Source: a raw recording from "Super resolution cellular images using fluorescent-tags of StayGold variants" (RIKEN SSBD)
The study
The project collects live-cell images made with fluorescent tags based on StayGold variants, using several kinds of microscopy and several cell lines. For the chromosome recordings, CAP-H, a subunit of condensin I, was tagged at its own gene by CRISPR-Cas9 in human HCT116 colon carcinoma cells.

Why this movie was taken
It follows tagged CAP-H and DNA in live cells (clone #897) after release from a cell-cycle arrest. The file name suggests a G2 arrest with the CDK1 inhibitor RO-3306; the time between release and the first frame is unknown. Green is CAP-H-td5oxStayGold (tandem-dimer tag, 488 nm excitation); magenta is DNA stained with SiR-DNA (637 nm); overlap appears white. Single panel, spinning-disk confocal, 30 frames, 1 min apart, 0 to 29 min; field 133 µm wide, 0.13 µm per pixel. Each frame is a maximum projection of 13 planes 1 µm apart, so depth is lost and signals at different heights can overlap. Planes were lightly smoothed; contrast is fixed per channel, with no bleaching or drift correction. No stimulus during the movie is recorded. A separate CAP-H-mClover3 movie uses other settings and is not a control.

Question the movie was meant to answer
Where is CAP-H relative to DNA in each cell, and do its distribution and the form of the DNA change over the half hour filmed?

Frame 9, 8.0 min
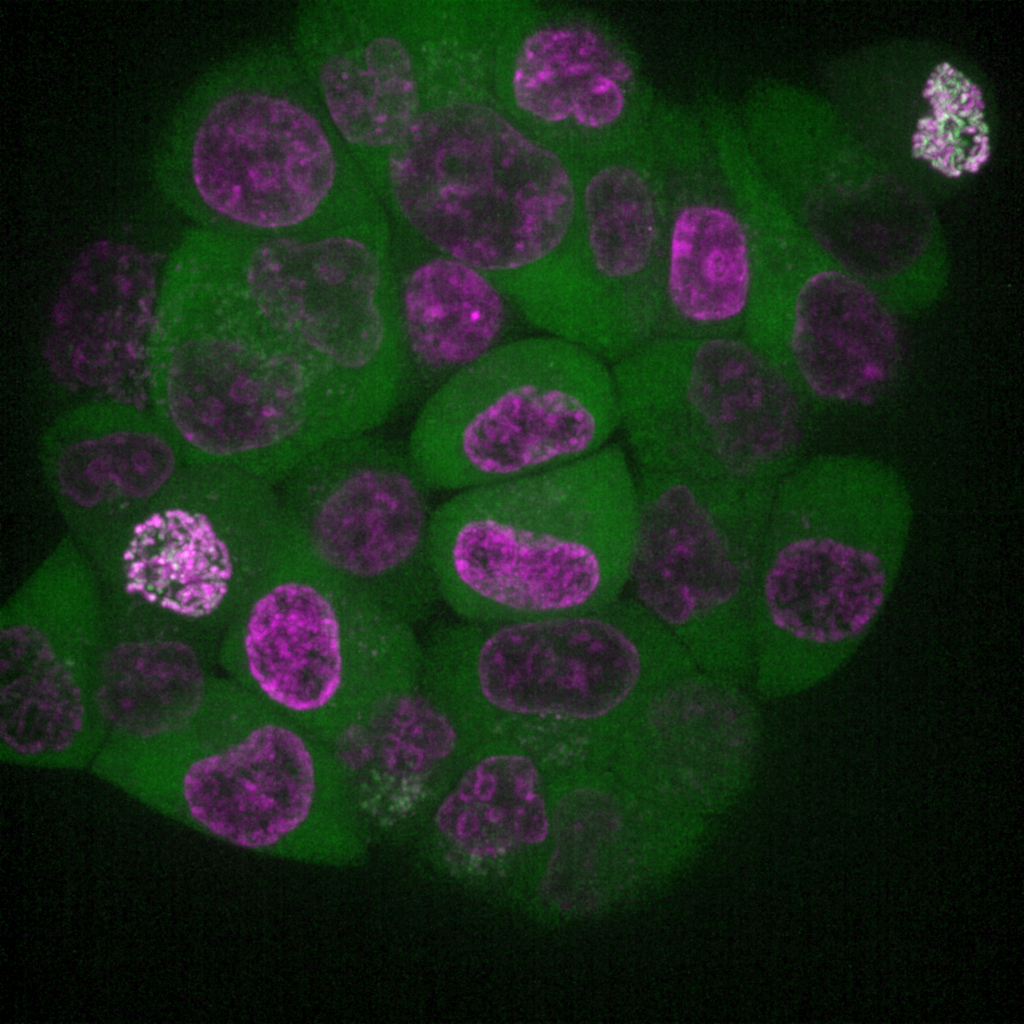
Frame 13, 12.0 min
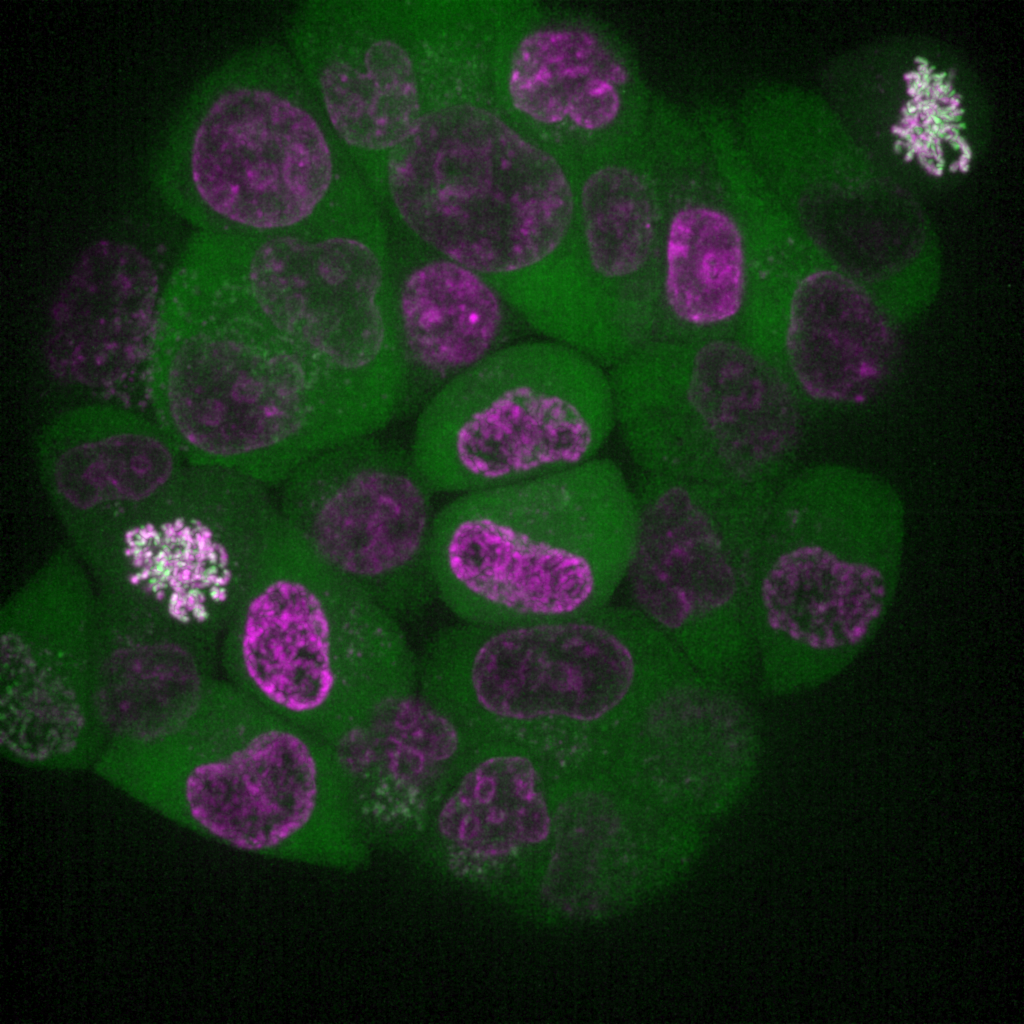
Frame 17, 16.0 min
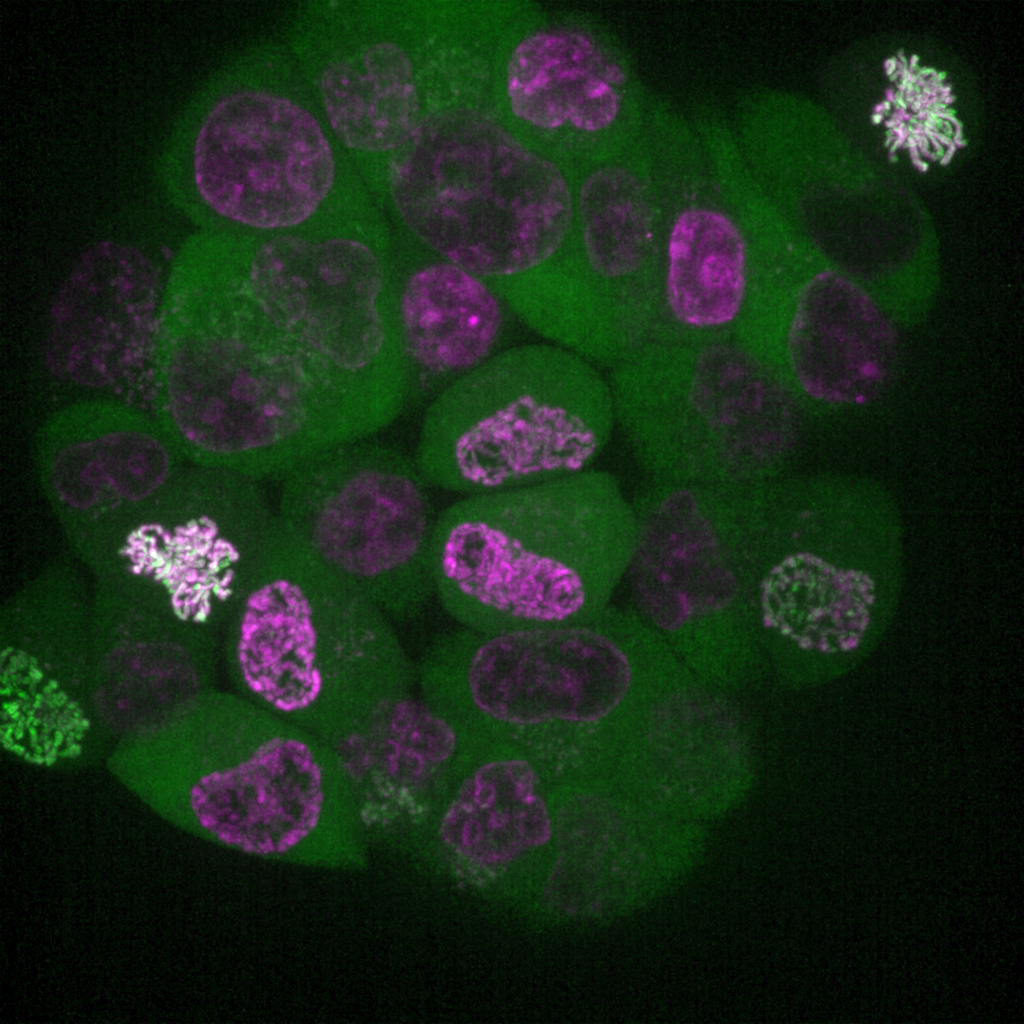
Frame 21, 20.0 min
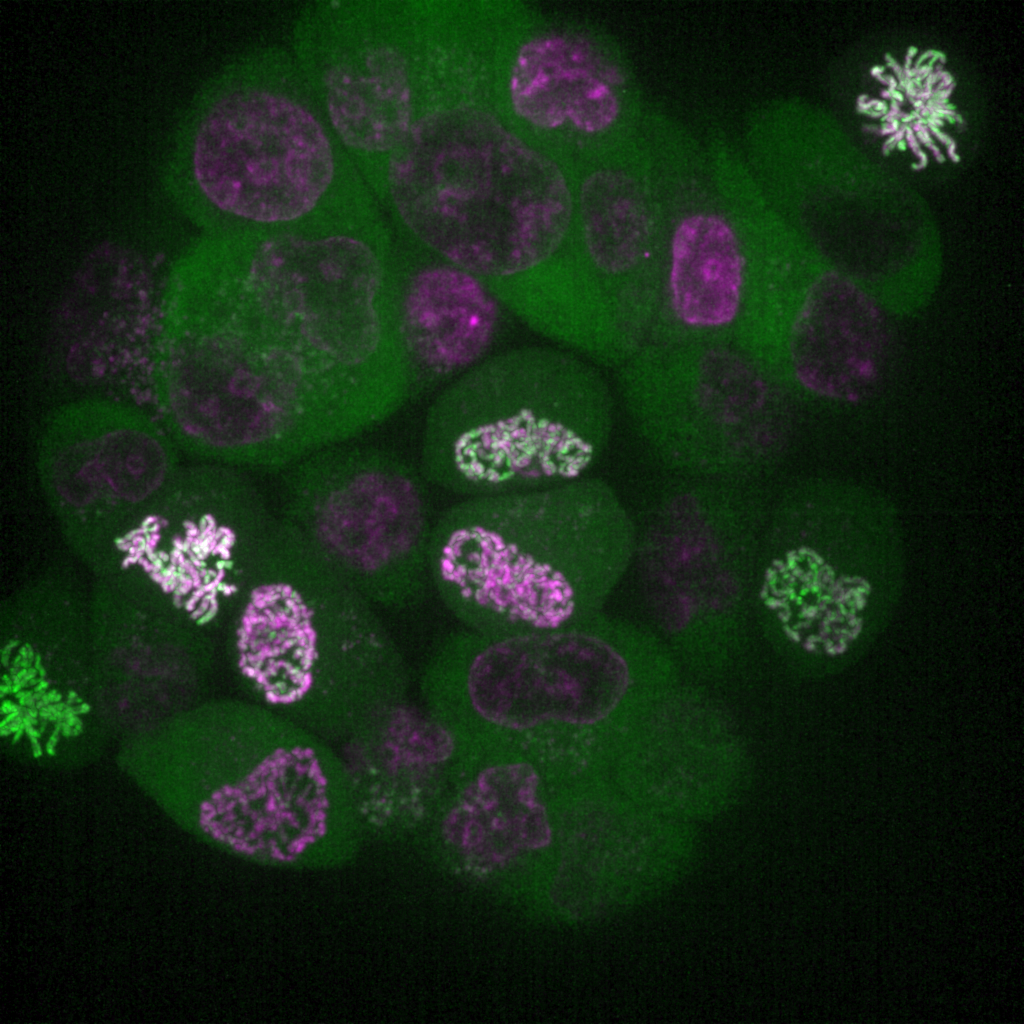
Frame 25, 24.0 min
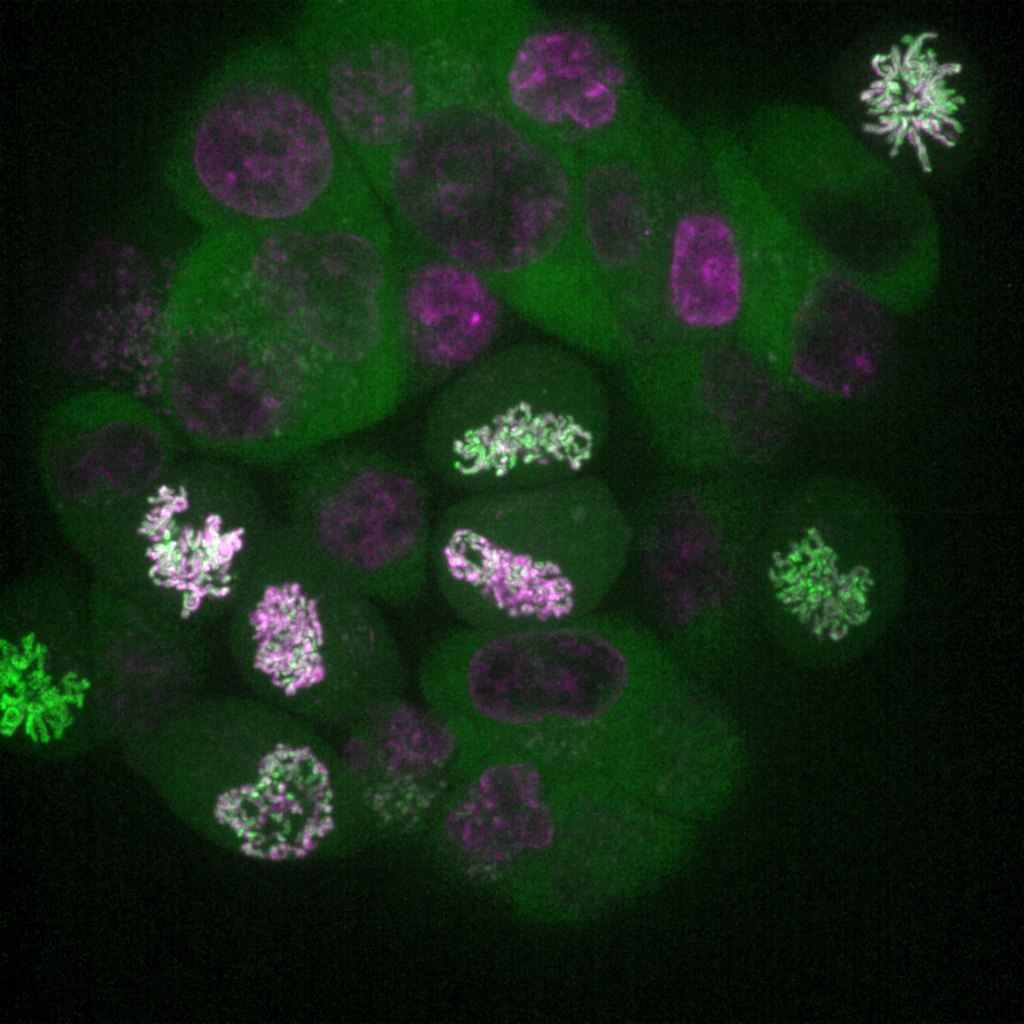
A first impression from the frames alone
One-sided notches, crescents and long-lived rosettes could mean these cells enter mitosis with unseparated spindle poles. Seen: the angular cell develops one visible notch while CAP-H is still outside the nucleus. The notch persists through CAP-H loading, and the chromosomes end as a crescent of rods pointing away from it. The first cell holds a radial rosette for at least 10 min, the fourth cell becomes radial, and the second and upper central cells become concave. No cell forms a settled plate, although the first began loading at least 29 min before the end and the second about 24 min before. Known: arms radiating from one focus are typical of monopolar spindles, but a normal prometaphase ring seen end-on looks similar; CDK1 promotes Eg5 binding to spindle microtubules and so pole separation. Inference: if CDK1 was inhibited and then released, chromosome condensation and envelope opening could outrun pole separation, giving transient one-pole figures. The notes consider only an end-on bipolar spindle.

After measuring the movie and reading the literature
Notched and star-shaped chromosome sets in early division
In this one movie three of seven dividing cells have a single dent in the nucleus as the tagged protein enters and two later form chromosome stars, but without a marker for the spindle poles the movie cannot show whether the poles were together or apart, and normal early division seen from different angles would look similar.

The deciding test cannot be run: no pole marker, z-planes or unsynchronised control is available. The movie therefore cannot say whether these cells entered mitosis with unseparated poles.

The shapes are real in part. At CAP-H entry, three of seven measured cells have one notch, four have none and none has an opposed pair. The angular cell is clearest. Its dent is 0.9 µm deep at frame 11, ten minutes before CAP-H over DNA exceeds the cytoplasm, and 3.8 µm at frame 29 in nearly the same direction. Its chromosomes end as a crescent of rods. Two of seven cells form rosettes, two become concave, and none forms a settled plate.

I first took later opposed notches as evidence for two poles. A chance comparison weakened this: opposed pairs occur in three of seven cells at 5-8 minutes and four of six at 10-13 minutes, where randomly placed notches would give about 1.6 and 2.5. With a stricter depth they fall to none and two. Notch counts favour neither reading, and the single notches at entry count mildly against mine.

Normal early mitosis still explains the figures best, at about 60%. Five cells had only 9-15 minutes after entry, too little to expect a plate; the first had 28 minutes without one, which is less comfortable. The first cell's rosette was preceded by a narrow bar that widened into a disc, as a tilting ring would, though a one-sided dome could look similar. Centrosome-linked envelope invaginations are known.

The proposed drug mechanism is untested. CDK1 phosphorylation of Eg5 is required for bipolar spindles in frog extract (PMC2592692). Yet CDK1-inhibited U2OS cells arrest with separated centrosomes (PMC7262599), and after release most are said to have nearly full-length spindles at envelope breakdown (PMC13258745). Those cells carry an analogue-sensitive CDK1 and are not HCT116. Here even the drug is inferred from the file name.

Projection matters. Collapsing 13 planes hides a notch above or below the nucleus, so it can make a two-pole cell look one-sided and a tilted ring look like a crescent. It could have produced the apparent asymmetry, although not the rods or the visible dent. Notches of 0.4-0.6 µm also depend on segmentation.

The CAP-H/DNA ratio in the angular cell leans towards the notch but stays within random spread at frames 23-30; focus fitting works only for full rosettes.

The passages I read of the source paper (PMC11009113) do not discuss these shapes. Incomplete pole separation at envelope opening is already known in other cancer cells. One to three cells here remain candidates; nothing new is established.

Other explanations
1. Poles incompletely separated at entry in a minority, 1-3 of 7 cells (angular; perhaps upper central, fourth), about 30%. For: single dents at entry; rods fanning from the angular notch; CAP-H-rich signal displaced towards that notch in 8 of 8 frames tested. Against: in f23-30 those offsets (0.9-1.8 µm) are below the 95% random level; f20 (3.14 vs 2.11 µm) exceeds it but precedes CAP-H loading, so it likely reflects cytoplasmic signal at the rim. A second pole above or below the nucleus would be hidden.
2. General delay of pole separation caused by the release, about 5%. For: CDK1 phosphorylation is needed for enough Eg5 on spindles in Xenopus extract; the non-phosphorylatable mutant gave 73% monopolar spindles (PMC2592692). Against: centrosomes separate under CDK1 inhibition in cdk1-as U2OS; 4 of 7 cells have no notch at entry. The drug is only inferred.
3. Nuclear shape or crowding, about 5% as main cause, likely contributory. For: both central nuclei are elongated from f1; the second cell's gap swings about 55 deg. Against: the angular dent deepens toward entry.
4. Segmentation artefact: unlikely for the large dents, visible by eye; likely for notches of 0.4-0.6 µm, whose count depends on threshold.
5. Perinuclear actomyosin contraction after envelope breakdown (PMC13258745): may add inward shape change, not a dent ten minutes before entry.

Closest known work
Nearest: PMC7262599 (opened by keyword). Same: G2 arrest by CDK1 inhibition and pole position before envelope breakdown. Differs: centrosomes imaged; U2OS cdk1-as with 1NM-PP1; arrests with separated centrosomes. It states that separation may occur in prophase or prometaphase. Left as new here: nothing established; only the untested possibility in HCT116.
PMC13258745 (opened by keyword): RO-3306 release in HCT116, U2OS, RPE1 and HeLa. Same cell line and probably drug; scores polar chromosomes at metaphase, and its statement on spindle length concerns U2OS cdk1-as.
PMC10791920 (opened by keyword): MDA-MB-468 cells often show incomplete centrosome separation at envelope permeabilisation, without this arrest.
PMC4490568 (opened by keyword): prophase and prometaphase separation, CDK1-Tiam1-Pak opposing Eg5.
PMC2592692 (opened by keyword): CDK1 site on Eg5 needed for bipolar spindles in Xenopus extract; not cells, no G2 release.

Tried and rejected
Opposed notches as evidence of two poles: my main earlier argument, dropped because opposed pairs were 3 of 7 and 4 of 6 against 1.57 and 2.46 expected by chance, and absent at entry. Focus fitting: recovers the rosettes only; in the angular cell at f30 the one-focus fit falls outside the notch (0.38, shuffled 0.15) and two foci give 0.49. CAP-H/DNA ratio as centromere proxy: mostly within random spread; in the fourth and upper central cells not towards the main notch. Three of four interphase control masks. mClover3 movie as unsynchronised control: history unknown. Left edge cell: cut by the frame. Searches for monopolar figures after RO-3306 release found no direct report.

